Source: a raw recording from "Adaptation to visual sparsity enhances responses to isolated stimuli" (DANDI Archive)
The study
The authors image genetically targeted neurons of the motion-vision pathways in the optic lobe of living, head-fixed Drosophila viewing light and dark patterns. They ask whether and how these neurons adapt to stimulus sparsity, that is, whether contrast changes are rare and isolated or dense.

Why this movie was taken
It is one recording of many, collected across cell types and flies to compare visual responses; it was not chosen for what it shows. It films L3 lamina neurons, postsynaptic to photoreceptors, expressing GCaMP6f (brighter = more calcium) in a 2-7-day-old female, in one optic-lobe plane. Top: fluorescence. Bottom: difference from each pixel's clip median (grey none, white brighter, black dimmer). The clip is one minute (0 to 59.69 s), starting 5.8 min into a 15 min recording; 195 frames, each averaging 4 raw frames, about 0.31 s apart at the stated 13 frames/s (the file also carries a conflicting rate of 3). Averaging and smoothing hide fast or fine changes. Stimulus identity and times, and scale, are not recorded. Speckle is photon noise, paired black and white edges may be tissue motion, and faint stripes may be stray stimulus light. No bleaching correction; orientation may be rotated or mirrored.

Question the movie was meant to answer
Does L3 calcium signal change during visual stimulation, and if so where, when and in which direction?

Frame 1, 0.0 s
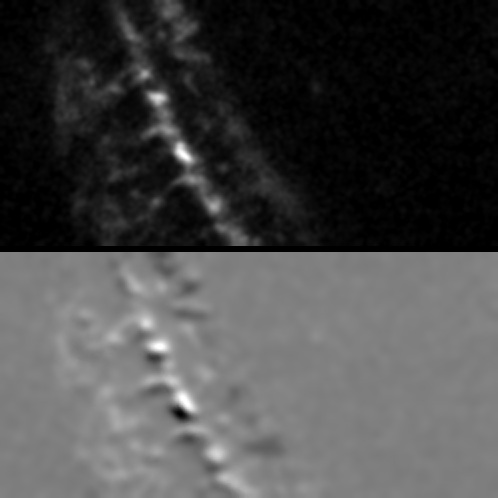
L3 neurons are lamina monopolar cells, one per visual column, and they carry information about luminance and darkening from the photoreceptors into the medulla. From other work, R1-R6 release histamine in light, which opens chloride channels on L3 and hyperpolarizes it. Dimming lifts this inhibition, so L3 depolarizes with graded potentials, calcium enters its terminal, and acetylcholine is released onto medulla neurons such as Tm9, an input to the OFF motion pathway (PMC11450186). L3 calcium is therefore expected to rise in darkness and fall in light, with a sustained component (PMC8967382). The experiment asks whether this signal depends on how sparse or dense the contrast changes are.

GCaMP6f here marks a row of beads, probably L3 axon terminals lined up column by column in medulla layer M3. Thin processes meet the row from one side and may be incoming axons, though the plane alone cannot prove this. Fainter bands flank the row.

The terminals already hold detectable indicator signal, uneven from column to column, which could reflect calcium, expression or focus. Most of the brightest beads carry a bright edge against a dark one, all in the same direction, so the tissue sits slightly displaced from its median position. This frame therefore does not yet show a calcium response.

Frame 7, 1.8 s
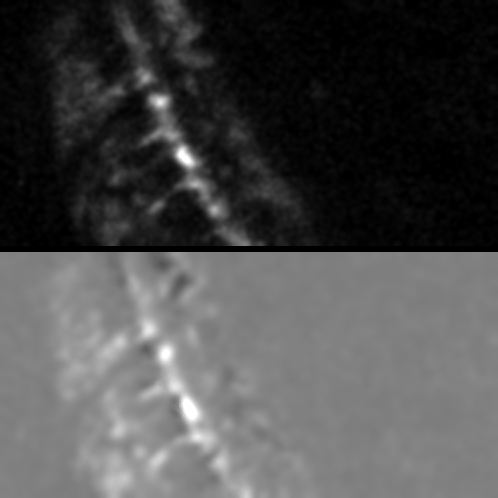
L3 terminals are probably gaining calcium together, although the step is only one frame old. Through the first 1.5 s the row first brightened and then eased: allowing for sideways shift, it stood about 18% above its clip median at 0.3-0.6 s and only 3-6% above it by 1.2-1.5 s. The paired edges in those frames show displacement, but they do not account for that modest loss.

At 1.8 s the row is about 24% above its median, the diffuse patch on the process side about 50% and the spots there about 80%, while the opposite band gains less than 10%. Sideways displacement would not add fluorescence in this way. If this is calcium, dimming across many columns would be the likely cause, by relieving histamine inhibition so that the terminals depolarize and calcium channels open.

A focus shift could produce a similar gain. The processes stand out more because they are brighter; they gain no fine detail relative to their brightness, so refocusing is not specifically supported. A response should persist or decay smoothly over the next frames.

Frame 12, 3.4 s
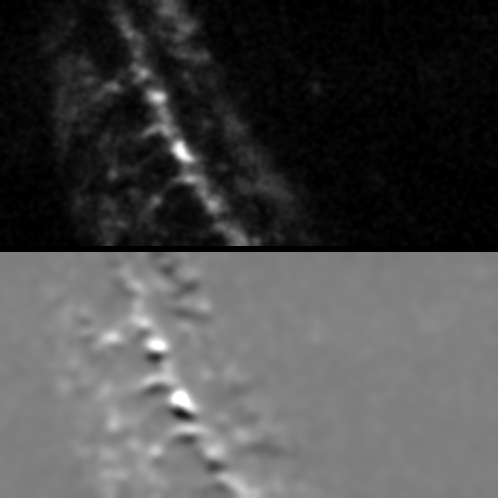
The L3 terminals probably held raised calcium for more than a second, with the level now easing. The row stood 19-33% above its clip median from 1.8 to 2.8 s, and by 2.8 s the dark partners seen at 2.2-2.5 s had nearly gone while the row was at its brightest, so sideways displacement does not explain the gain. This strengthens the earlier calcium reading, although a slow focus change remains possible.

At 3.1 s the excess had weakened along much of the row, while the brightest terminal stayed high. If this is calcium, somewhat brighter input or adaptation could have closed some calcium channels, with clearance and GCaMP6f unbinding setting the fall; without stimulus times these cannot be separated. The unevenness could reflect different input per column, or focus.

At 3.4 s the beads and processes carry matching bright and dark edges because the tissue has shifted. Allowing for that shift, the row is still about 13% above its median, so the terminals have lost part of the gain rather than all of it.

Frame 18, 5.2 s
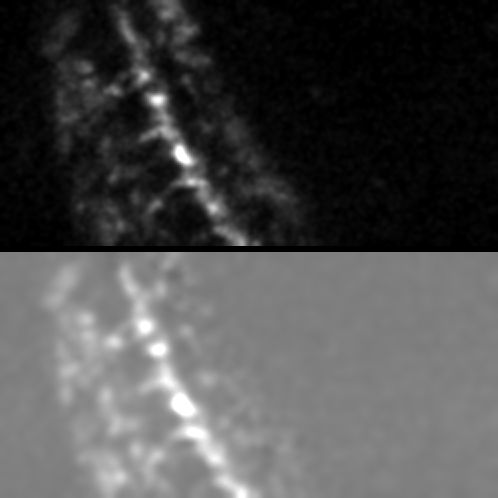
The L3 terminals have probably kept raised calcium throughout this interval and now rise to their highest level so far. Allowing for sideways shift, the row stayed 16-24% above its clip median from 3.7 to 4.9 s, even where paired edges made it look merely displaced. At 5.2 s it reaches about 42%, with almost no dark partners, the process-side patch about 66% and the spots there about 93%. If this is calcium, continuing dimness across many columns could keep the terminals released from histamine inhibition, with a further dimming opening more calcium channels and promoting transmitter release.

This changes my earlier picture of a rise that had begun to decay: the terminals look elevated as a group, with ripples of 10-20% riding on that level. The ripples could be responses to a changing stimulus or small focus changes.

The opposite band gains only 8-16%, and its displacement streaks fade. An elongated patch newly stands out in the process-side band, so refocusing may add to the 5.2 s peak; persistence would favour calcium, though not prove it.

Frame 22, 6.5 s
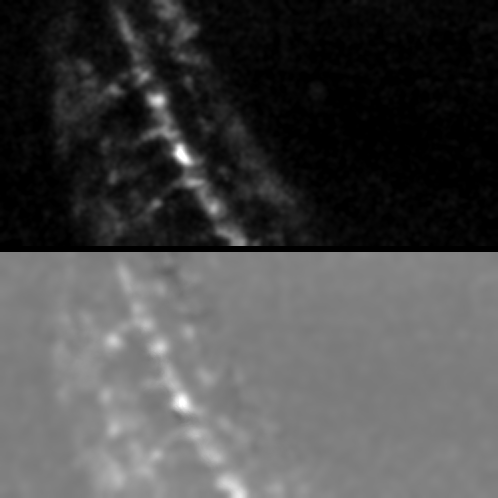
The L3 terminals probably kept raised calcium and then lost part of it. Allowing for sideways shift, the row fell from about 42% above its clip median at 5.2 s to 27-36% at 5.5-5.8 s, 30% at 6.2 s and 17% at 6.5 s, with little dimming beside the beads. It never reached its median, so this is a ripple on a raised level rather than the end of a response. A gain that outlasts several changes of tissue position fits calcium better than sideways motion, and the steady background outside the tissue argues against a simple wash of stray light.

If this is calcium, partly returning light could have restored some histamine inhibition, or calcium entry could have declined in continued darkness. A fall over 0.3-0.6 s is compatible with calcium clearance plus GCaMP6f unbinding. The process-side patch fell more steeply, from about 66% to 29%, while the spots beside it held about 58%. The loss is therefore uneven, perhaps through different input or focus.

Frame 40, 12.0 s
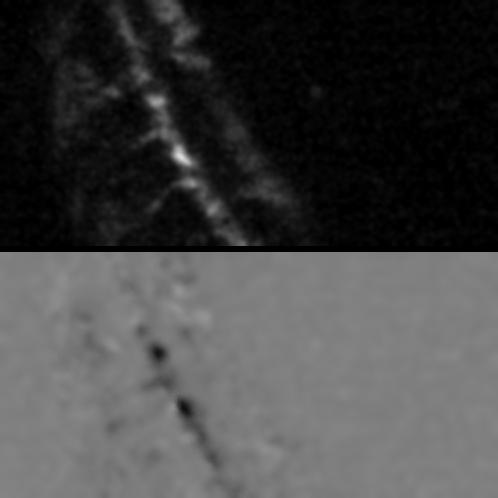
The L3 terminals probably ended a long high-calcium state here, falling within about 0.6 s to well below their clip median. Until then the row stayed above its median in every frame, by 10-35%: high at 6.8-7.7 s, lower at 8.0-10.8 s and high again, at about 30%, by 11.1-11.4 s. Displacement edges came and went without removing that excess.

The row then dropped from about 31% above its median at 11.4 s to 1% at 11.7 s and 20% below it at 12.0 s. The terminals, linking processes, process-side patch and spots all fell together, with little bright compensation, and the opposite band changed by less than 10%. About half of the excess went per 0.3 s frame, which suits calcium clearance plus GCaMP6f unbinding; its half-decay was near 0.3 s in hippocampal dendrites (from PMC5138832).

The faint stripes that may be stray stimulus light strengthened at 11.7 s, the frame in which the fall began. Brighter light would restore histamine inhibition, hyperpolarize the terminals and close their calcium channels, so this timing supports a response to light, though it is indirect. A focus shift is less likely, because so many parts fell together while the opposite band did not lose signal with them.

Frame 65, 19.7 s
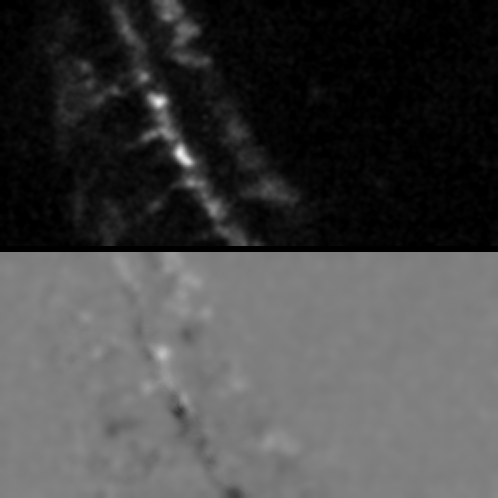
The L3 terminals probably spent most of this interval in a low-calcium state, which strengthens the decrease that began at 11.7 s. The row was about 22% below its clip median at 13.2 s and 29-32% below it from 16.9 to 18.5 s, along nearly its whole length, with linking processes and process-side spots dimmer too. There was little bright compensation beside the row, so sideways motion cannot explain the loss. The faint stripes that may be stray light also stayed stronger than before 11.7 s. If light was on, sustained histamine release would have kept chloride channels open and the terminals hyperpolarized, limiting calcium entry and acetylcholine release.

The low state was not continuous: at 14.5-14.8 s the row briefly returned to its median or just above, and at 15.7 s it nearly did, before falling again. By 19.7 s most of the deficit has gone. One terminal is above its median while the brightest one and its neighbours remain about 10% low, so recovery is uneven. Such reversal argues against bleaching.

The opposite band shares little of this: its part beside the row's far end dims by at most about 10%, and its other part hardly changes.

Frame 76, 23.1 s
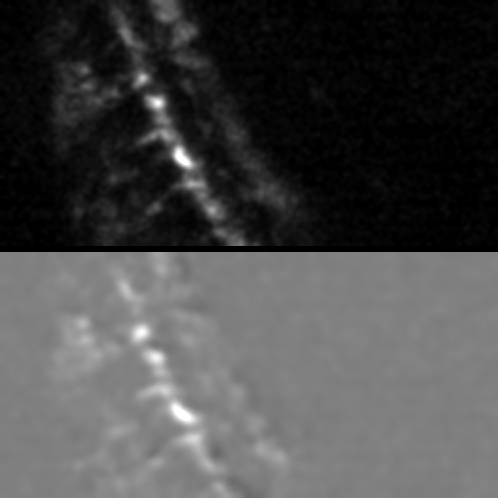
The L3 terminals probably swung from low to high calcium within about 1.3 s, reaching their largest gain since the 12.0 s drop. The row was about 7% above its clip median at 20.9 s, 16-20% below it at 21.5-21.8 s, 6-9% above it by 22.2-22.5 s and 16% above it at 23.1 s, with few dark partners. That is still less than half of the 5.2 s peak. If this is calcium, a light-to-dark change could have relieved histamine inhibition across many columns, letting the terminals depolarize and calcium enter.

The patch on the process side swung from about 30% below its median to 33% above it with the row, supporting the earlier idea of shared activity, perhaps in other parts of the same neurons. The opposite band follows weakly, gaining 6-12%.

The linking processes become brighter but gain no fine detail relative to their brightness, so refocusing is possible but not specifically supported. The reversal within seconds again argues against bleaching. Because the possible stray-light stripes do not change clearly with this swing, its cause is less certain than that of the drop at 11.7-12.0 s.

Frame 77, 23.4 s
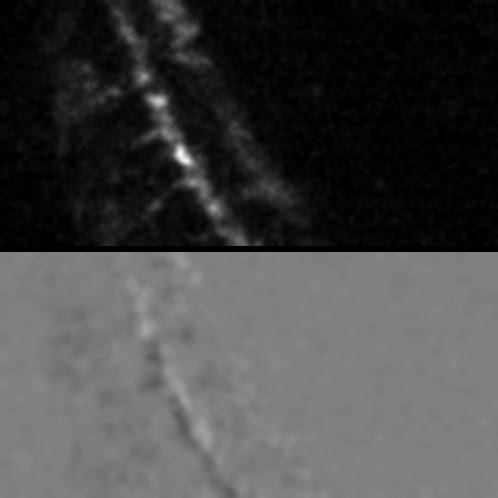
The L3 terminals lost more than half of the 23.1 s gain within a single 0.3 s frame, a fall that calcium could still make. Measured from the recent low at 21.8 s, the row's excess dropped by nearly 60%, to about 5% below its clip median. Returning light could restore histamine inhibition and close calcium channels. GCaMP6f fluorescence had a half-decay near 0.3 s in hippocampal dendrites (from PMC5138832), and clear responses in other L3 recordings of this set also lose about half their excess in one frame, so the speed alone does not exclude calcium.

Along most of the row, the terminals now carry a dark edge on the process side and a bright one opposite, so the tissue has also shifted sideways. The process-side patch fell faster than the row, losing about three quarters of its excess and dropping below its median.

I therefore trust the patch's peak less than the row's: movement or focus probably supplied part of it. A smaller calcium rise beneath it remains possible, but this frame cannot show whether it persists.

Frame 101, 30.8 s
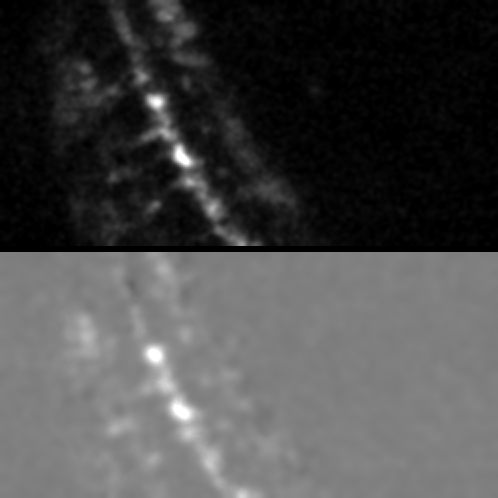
The L3 terminals probably went through repeated lows broken by short shared rises, ending in the strongest rise since the 12.0 s drop. The row was 19-27% below its clip median at 23.7-24.3 and 25.8-26.8 s and about 16% below it at 28.0 and 29.5 s. In between it rose to about 9% above its median at 24.9 s, close to it at 27.4 and 29.8 s, and 6% above it at 28.9 s, when the brightest terminal led at 14%. The rises came roughly 1-2.5 s apart and most lasted only one or two frames.

By 30.8 s the row is about 23% above its median, up from 12% below it one frame earlier, and the gain centres on the beads with almost no dark partners. If this is calcium, brief dimming across many columns could relieve histamine inhibition and reopen calcium channels each time, as a patterned or flickering scene might do. The process-side patch and spots reversed with the row, strengthening the case for shared activity, while the opposite band was already about 10% above its median and gains little.

The row's far end gains like the rest, but small movements of the brain along the line of sight could also produce such brief, shared swings. Persistence is untested.

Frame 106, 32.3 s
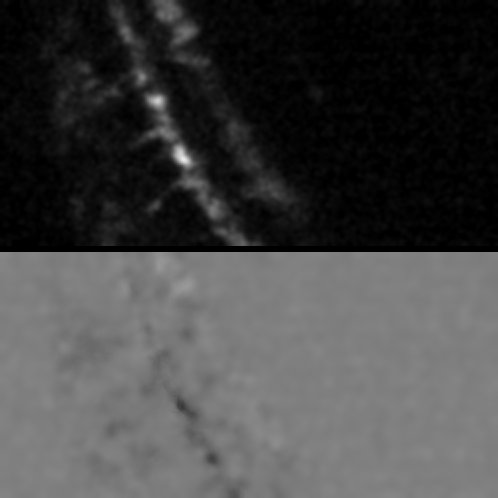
The L3 terminals probably kept a reduced calcium gain for about 1.2 s after 30.8 s, then dropped below their clip median by 32.3 s. The row fell from about 23% above its median to 5% at 31.1 s and stayed 1-8% above it until 32.0 s, well clear of the 20-27% deficits of the earlier lows. The process-side patch lost its excess at once, from 30% above its median to 8% below it, so focus or movement may have enlarged its peak, and it is weaker evidence for shared activity. The row was about 8% above its median at 31.7 s, though dark edges beside the terminals show displacement.

At 32.3 s the row is about 13% below its median with little bright compensation, which sideways motion alone would not produce. If this is calcium, returning light could have restored histamine inhibition and closed calcium channels. A fall of this size over one frame is within what GCaMP6f can follow. The opposite band loses only about 5% and stays near its median, so the loss is mainly in the row and its process side. The low state is one frame old.

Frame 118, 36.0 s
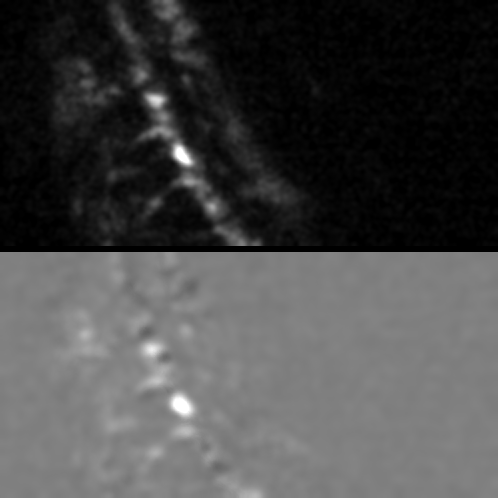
The L3 terminals probably stayed in a mostly low-calcium state until 35.7 s, with brief interruptions, before rising together at 36.0 s. The low state did outlast 32.3 s: the row was about 26% below its clip median at 33.5 s and 19-21% below it at 35.4-35.7 s with little bright compensation, which fits sustained histamine inhibition if light was on. It recovered partly at 32.6 and 34.2 s and reached its median at 34.8 s, when most terminals, not just the brightest, had gained.

At 36.0 s the brightest terminal and another along the row stand out above their medians, but the rise is shared: compared with one frame earlier, every terminal measured gains 25-34 points, and those that still look neutral have climbed from a deficit. Dimming across many columns would explain this better than darkening confined to a few.

The linking processes and the process-side patch gain as well. The fine pattern of the tissue changes more at this step than at any earlier one, so movement or a focal-plane shift probably supplies part of the gain.

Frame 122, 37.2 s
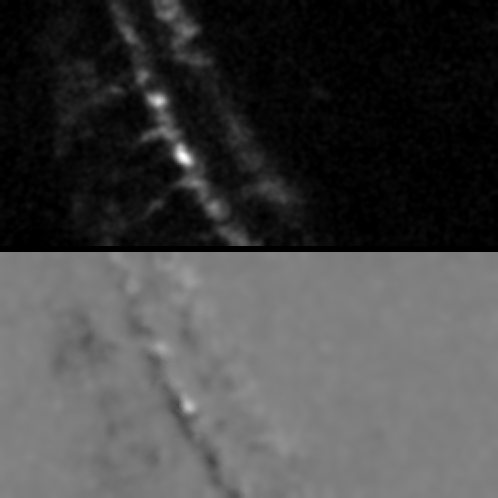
The L3 terminals probably kept an intermediate calcium level for about 0.9 s after 36.0 s, then began to lose it. The row stayed within a few percent of its clip median from 36.3 to 36.9 s, about 20 points above the low of 35.7 s, and it was still 4% above its median at 36.9 s. Most terminals share this residual rather than the brightest one alone, so it fits shared input better than stronger local darkening in one column, though a lasting focus offset could mimic it.

The process-side patch flipped about 20% below its median already at 36.3 s and stayed low while the row did not. That mismatch supports the earlier view that a focal-plane shift inflated the 36.0 s peak, at least in the patch.

At 37.2 s a dark edge runs along the row's process side, with bright counterparts mainly at two terminals. The tissue has shifted sideways, but allowing for that the row is still about 11% below its median and the patch and spots about 27% below theirs, so there is some net loss. Renewed histamine inhibition could cause it; one frame cannot separate that from focus.

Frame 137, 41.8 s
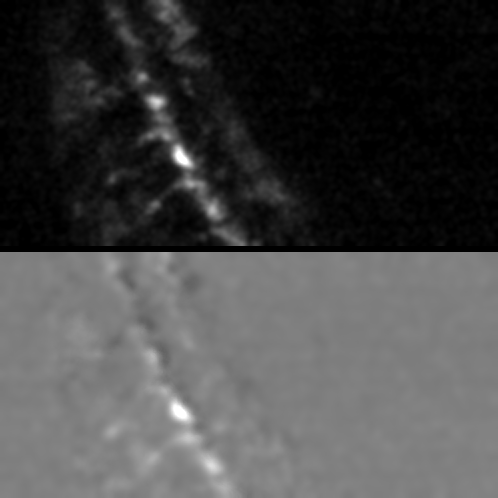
The L3 terminals probably fell into a low-calcium state by 37.5-37.8 s, recovered partly at 38.5 s, fell again by 39.4 s, rose together by 40.3 s, dropped by 41.2 s and were rising at 41.8 s. The lows, 21-24% below the row's clip median, run along most of the row with little bright compensation, supporting the net loss suspected at 37.2 s. At 40.3 s the row is about 12% above its median, broadly and with few dark partners. If this is calcium, alternating light and dark could impose and relieve histamine inhibition, closing and reopening the terminals' calcium channels; steps of 0.6-0.9 s are compatible with GCaMP6f.

The 41.8 s gain takes the row about 9% above its median, but it is less even: dark edges flank part of the row, and the terminals at the process-rich end remain near or below their medians, so displacement or refocusing may contribute.

The brightest terminal swings most in absolute terms, but scaled to its own level its gain at 40.3 s is matched by a neighbour, so stronger darkening in its column is not supported. The opposite band follows only weakly, by 10% or less.

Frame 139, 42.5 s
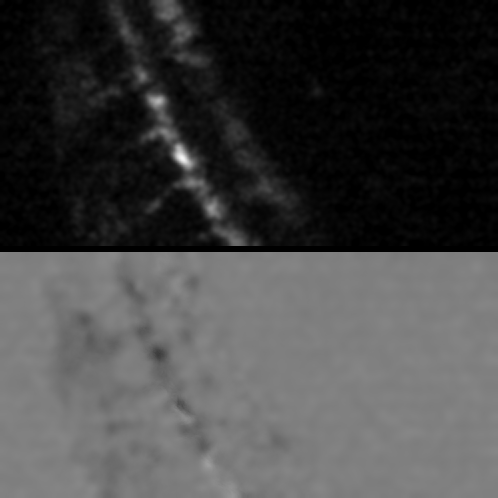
The L3 terminals probably kept the 41.8 s gain until 42.2 s, then lost more than half of it by 42.5 s. At 42.2 s the row was still about 8% above its clip median although the displacement edges had changed direction, so sideways motion is unlikely to explain the gain. The brightest terminal and those toward the far end stood 9-19% above their medians, while terminals nearer the other end had only climbed back from a deficit. This makes the 41.8 s rise more credible, and shared, though uneven.

At 42.5 s the row is about 10% below its median, and the process-side patch and spots are 22-34% below theirs, with little bright compensation. If this is calcium, returning light could have restored histamine inhibition across many columns and closed calcium channels. The row's fall is not too fast for clearance and GCaMP6f unbinding, but the patch dropped all the way to its low level in the same frame, so refocusing probably contributes there. The far end stays slightly raised, through different input or focus, and the low state is only one frame old.

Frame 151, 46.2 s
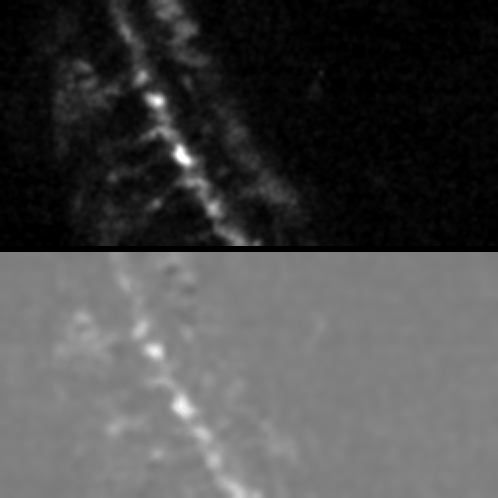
The L3 terminals probably stayed in a low-calcium state until 45.8 s, then gained calcium together by 46.2 s. The 42.5 s drop persisted: at 42.8-43.4 s, and again from 44.3 to 45.5 s, the row was 19-24% below its clip median with little bright compensation, and at 43.7 s it recovered briefly to about 7% below. The far end joined the low by 42.8 s, so its earlier elevation gives little support for different input there. If light was on, continuing histamine inhibition could have kept calcium channels closed.

At 46.2 s nearly the whole row is elevated with few dark partners, by about 16%, up from 15% below its median one frame earlier. Terminals that had been dimmest and one already near its median all gain. Dimming across many columns could depolarize them, and a rise this quick is compatible with GCaMP6f. The process-side patch and spots rise by a similar amount, to 20-23% above their medians. Branches there stand out more because they brighten, but refocusing could still add to the gain. The opposite band gains only 5-11%. Persistence is untested.

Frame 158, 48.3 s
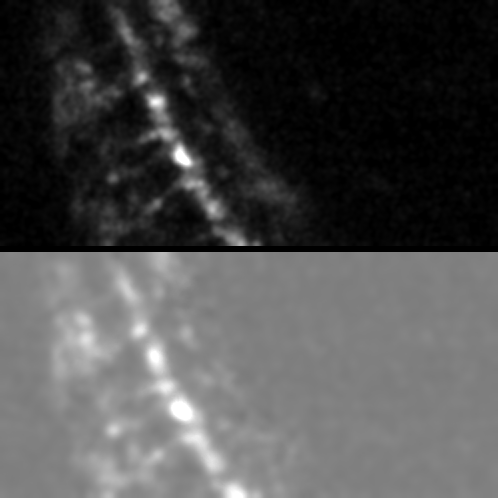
The L3 terminals probably held raised calcium for about 2 s after 46.2 s, their longest high state since the one that ended at 11.4 s. The row stood 23-34% above its clip median at 46.8-47.7 s, and by 48.3 s it is about 38% above it along nearly its whole length, with few dark partners. Since it stayed high while displacement edges came and went, sideways motion cannot explain it. If this is calcium, prolonged darkening across many columns could have kept histamine inhibition low and calcium channels open, in keeping with the sustained component known in L3 (PMC8967382). The faint stripes that may be stray light have been weaker, on average, since 46.2 s than during the preceding low state, which agrees with dimmer light.

The elevation was uneven: it shrank to 6% at 46.5 s, when the process-side patch briefly fell below its median, and to 19% at 48.0 s. Each dip reversed within one frame, so movement or refocusing may have contributed.

The process-side patch and spots reach about 70% above their medians, as they did in the early high state, supporting common activity. The opposite band gains about 16%, so focus may still enlarge the 48.3 s peak.

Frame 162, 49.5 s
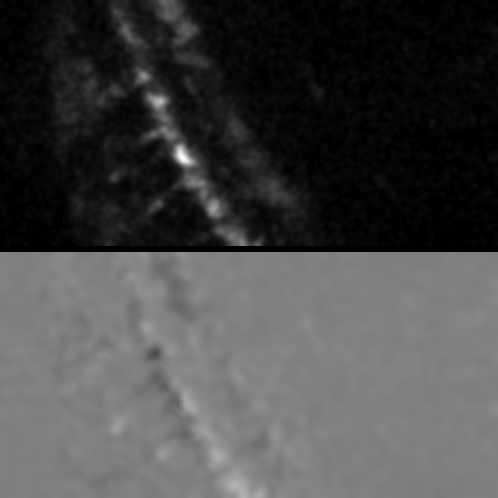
The L3 terminals probably kept raised calcium until 49.2 s, extending the high state that began at 46.2 s to about 3 s, then returned close to their median level by 49.5 s. The row eased from about 38% above its clip median at 48.3 s to 22-26% at 48.6-49.2 s, along most of its length, and at 49.2 s it had few dark partners, so the displacement seen at 48.9 s does not explain it. If this is calcium, prolonged darkening could have kept histamine inhibition low, with calcium entry declining after an initial peak.

At 49.5 s the row is only about 1% above its median. The second-brightest terminal is below its median, the brightest carries weak paired edges, and the far end stays about 23% raised. This is still some 25 points above the lows of 43-45 s, so the terminals have not re-entered that state. Returning light could have closed calcium channels, and half-losses within one frame are within reach of GCaMP6f. The process-side patch and spots lose their whole excess too, compatible with shared activity. However, one end of the opposite band dims by about 10 points in the same step, so movement or refocusing probably contributes, and the dip is only one frame old.

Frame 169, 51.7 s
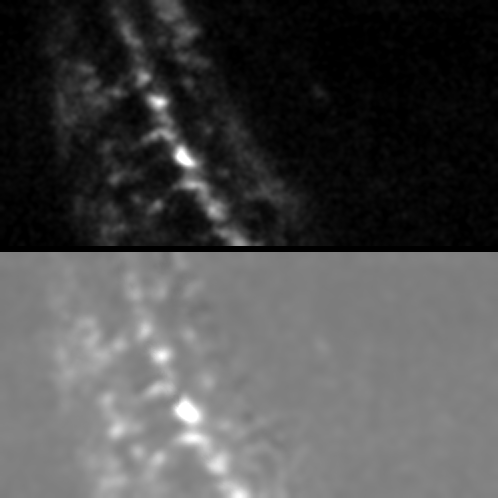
The L3 terminals probably regained raised calcium by 49.8 s, kept some of it unevenly, then rose together at 51.7 s. The 49.5 s dip reversed within one frame, so it was probably mostly movement or refocusing, not an end to the high state that began at 46.2 s. The row was about 23% above its clip median at 50.2 s with few dark partners. From 50.5 to 51.4 s it kept 9-18%; the brightest terminal carried paired edges along the row, indicating displacement, while terminals toward the far end stayed 18-45% above their medians.

At 51.7 s the row reaches about 30%, and the brightest terminal, its neighbours, the linking processes and the process-side patch all gain, with almost no dimming beside them. Prolonged darkening could keep histamine inhibition low and calcium channels open, with a further dimming adding calcium entry.

However, a new curved outline appears in the opposite band, and the pattern of this one-frame gain resembles the sustained elevation only loosely, so a focus shift may enlarge the peak. Brighter branches alone do not show refocusing, since they gain no fine detail relative to their brightness.

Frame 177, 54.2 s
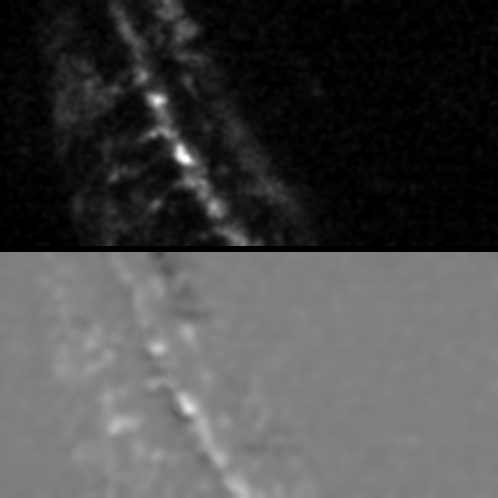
The L3 terminals probably kept raised calcium through this interval, at a lower level that shrank toward its end, extending the mostly high state to about 8 s. Much of the 51.7 s peak was lost in one frame, compatible with a focus contribution. Displacement edges then reversed direction between 52.0-52.6 s and 53.2-53.8 s, yet the row stayed 11-21% above its clip median throughout, and at 52.9 s most of it was elevated with few dark partners. Sideways motion alone cannot explain this.

By 54.2 s the terminals keep a modest excess of about 6%, most of it toward the far end, and the process-side patch has faded to about 20% while one bead there stays high. If this is calcium, sustained darkness could hold histamine inhibition low while calcium entry slowly declines through adaptation, or partial light could return. The possible stray-light stripes stayed weak, which gives no sign yet of brighter light.

However, part of the opposite band lies around 10% below its median through much of this interval while the row stays high, so a slow focal drift or tilt could add to, or mimic, a sustained response.

